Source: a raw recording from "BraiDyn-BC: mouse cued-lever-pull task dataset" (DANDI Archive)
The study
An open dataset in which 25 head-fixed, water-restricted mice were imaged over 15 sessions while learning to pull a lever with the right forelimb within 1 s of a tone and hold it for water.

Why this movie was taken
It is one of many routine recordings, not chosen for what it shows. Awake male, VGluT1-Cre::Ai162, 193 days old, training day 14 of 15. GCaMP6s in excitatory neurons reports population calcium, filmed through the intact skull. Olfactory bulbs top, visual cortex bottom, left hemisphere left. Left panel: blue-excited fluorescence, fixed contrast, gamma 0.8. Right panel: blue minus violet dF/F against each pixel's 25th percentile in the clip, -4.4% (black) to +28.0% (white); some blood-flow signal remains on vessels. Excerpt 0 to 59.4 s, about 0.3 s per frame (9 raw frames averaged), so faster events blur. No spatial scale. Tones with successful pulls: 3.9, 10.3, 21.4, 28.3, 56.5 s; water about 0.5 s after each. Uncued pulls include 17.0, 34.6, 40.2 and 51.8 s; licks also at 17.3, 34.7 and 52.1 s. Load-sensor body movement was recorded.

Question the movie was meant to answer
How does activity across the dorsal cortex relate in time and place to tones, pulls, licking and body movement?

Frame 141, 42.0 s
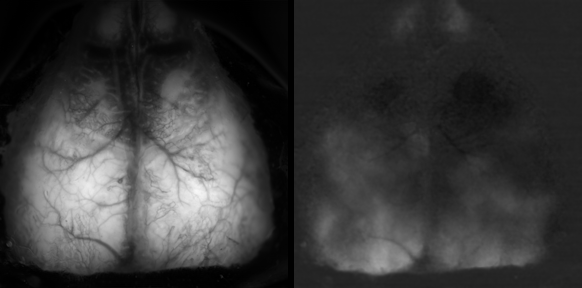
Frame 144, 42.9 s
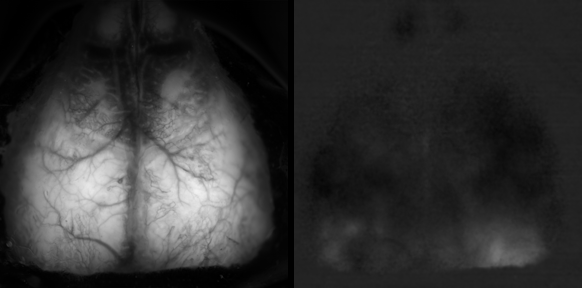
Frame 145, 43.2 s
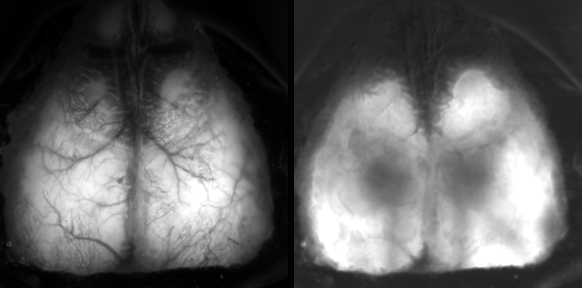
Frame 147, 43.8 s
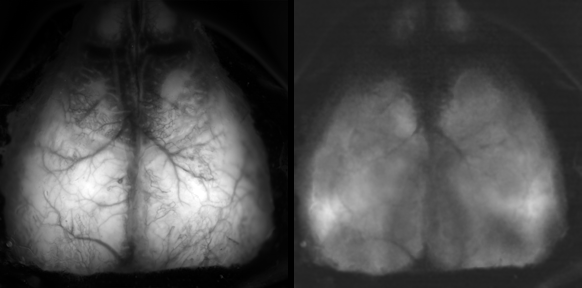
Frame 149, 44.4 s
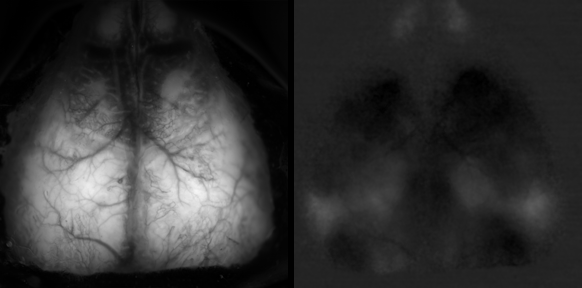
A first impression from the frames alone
A single largest, abrupt, brief cortex-wide burst: startle or arousal, or an epileptiform-like event?. Seen: cortex goes from near-quiet at 42.9 s to its largest average of the clip at 43.2 s in one frame, with barrel and visual areas clipped, then loses about half in 0.3 to 0.6 s, close to indicator clearance. Body load in that bin was below average, and no tone or lick is listed. The olfactory bulbs and midline vessels did not flash, which argues against a light artifact. The notes offer twitch, whisking, startle or arousal. One option they omit comes from established work: some transgenic GCaMP6 lines with broad excitatory expression show brief, high-amplitude, cortex-wide epileptiform events. Inference: this could be such an event with the lever movement as a twitch, or an ordinary startle or whisk to an unlogged stimulus. The graded regional pattern, the limb-area sparing and its uniqueness in the clip favour ordinary behaviour, so confidence in pathology is low.

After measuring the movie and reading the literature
Sudden cortex-wide flash beside a brief lever pull
Most of the mouse's upper brain surface lit up at once for about a second beside a brief uncued lever pull; similar flashes sat beside 9 of 10 sudden rises when this mouse rested, so an ordinary twitch or arousal response is likelier than a seizure-like event, but the cause was not tested.

The decisive tests for cause (face video, raw-rate frames, LFP) could not be run, and a pull link failed in the other mice.

At 43.2 s almost the whole dorsal cortex brightens within one 0.3 s bin. Mean signal goes from -0.2% to 19.1%, the largest value and the only one-frame rise of 6 points or more in the clip (19.3; next 5.9), then falls by about half in 0.6 s and undershoots. About 9% of cortex is clipped. Light, motion and repeated frames are unlikely: raw blue brightens as much, background stays dark, shift is at most 0.1 px, and bulbs barely change. Averaging sharpens its look: a rise of up to about 0.28 s fits the bins. The peak display clip and the 59.4 s excerpt also limit size and rate estimates.

Two points change the first reader's context. An uncued pull is logged at 43.1-43.4 s, and the same mouse has 10 abrupt rises in its rest clip, 9 of 10 beside a pull onset (chance 1.26, p=0.005). Under anaesthesia it has none that large.

Several results go against a simple movement account. The single coincidence in this clip is not significant (p=0.17), and 15 of 16 pulls here have no abrupt rise. In another mouse 6 of 7 abrupt events, and in a third 1 of 1, are not beside a pull. Body load was low. Limb-area sparing at onset (0.44) is not distinctive, since slower rest frames have a median of 0.43. The match with rest maps (0.87) barely exceeds random averages (95th percentile 0.81).

I still judge an ordinary twitch, whisk or arousal event most likely for this mouse (about 75%, inferred). Movement-linked wide activation is known (PMC8324299), as are brief whisking bouts with body twitches (PMC13326863). A movement-free state change is about 13%. An epileptiform event is about 10%: the rest rate of abrupt events, 0.17 Hz, lies within the published 0.1-0.5 Hz, and a discharge could itself jerk the lever. Against it, visual cortex was among the brightest areas, decays varied, no separate cluster was apparent by eye, 0/7 Slc17a7-Cre;Ai95 mice showed such events, though Ai162 was not tested, and the source authors saw none (Fig. S2 not viewable).

Seen: one abrupt, wide burst beside a pull, and a pull association at rest in one mouse. Untested: cause, direction, and whether whisking or a flinch came first. The dataset's 100 Hz face and eye videos could tell.

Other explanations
1. Startle to an unlogged stimulus: part of the 75%, perhaps a quarter of it. For: abrupt, wide, limb area late. Against: nothing logged; dark sound-attenuating box. Not separable here.
2. Epileptiform or interictal-like event: about 10%. For: over 10% dF/F, brief, bilateral; the 10 abrupt rest events in 59.4 s are about 0.17 Hz, inside the published 0.1-0.5 Hz; pull-locking is also what a discharge-driven jerk would give; prominence of this event in M2R and barrel is at or near the upper edge of the same mouse's events. Against: 1 event in 59.4 s here; visual areas among the brightest, whereas known events are strongest antero-laterally and usually weak in visual cortex; 0/7 Slc17a7-Cre;Ai95 mice, but Ai162 was not tested there; variable decays and no obvious separate prominence-width cluster, judged by eye in about one minute per movie; the source authors report no aberrant events.
3. Spontaneous state transition without movement, the pull a coincidence: about 13%. For: 7 of 8 abrupt events in two other mice are not beside a pull, and the clip-alone coincidence is p=0.17. Against: 9 of 10 in the same mouse at rest.
4. Artefact of light, motion, blood flow or processing: about 2% for the whole event. Against: dark background flat, shift at most 0.1 px, raw blue rises equally, regional map, no repeated frames. Averaging can exaggerate abruptness, not create the event.

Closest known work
Nearest: PMC12307678 (source, opened): pull-aligned cortex-wide activity and a statement of no aberrant events. Left as new: only a single-event description, and a one-mouse count that abrupt rises at rest sit beside pulls.
PMC5604087 (opened): interictal-like wide-field events in GCaMP6 lines. Same: large, brief, bilateral. Differs: antero-lateral, mostly Emx1/Ai93 mice, 0/7 in Slc17a7-Cre;Ai95, separate prominence-width cluster.
PMC8324299 (opened): widespread bilateral dorsal-cortex activity around movement. Same in kind; differs in being visually cued wheel turns.
PMC13326863 (opened): spontaneous brief whisking with whole-body twitches and pupil dilation. Same candidate behaviour; measures auditory cortex neurons, not cortex-wide bursts.
PMC9671502 (opened): slow wide-field changes before self-initiated lever pulls, not an abrupt burst.
PMC10238096 (abstract only): cholinergic and noradrenergic axon signals track arousal and whisking across dorsal cortex.
PMC6086366 (Daigle 2018, cited by the source): tried, not available.

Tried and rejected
Light flash, motion and repeated-frame artefacts. Uniqueness: true in the clip (1 of 1), false for the mouse (10 at rest). 'Limb sparing marks a special event': rejected, since slower rest frames have the same median ratio (0.43), and abrupt rest events range from 0.18 to 1.45. 'Abrupt events follow pulls in mice generally': rejected, 1 of 8 in the two other mice that have them. Map similarity of 0.87: weak. Area order cannot be measured below one 0.3 s bin. Not available: raw-rate frames, violet channel, face video, LFP.

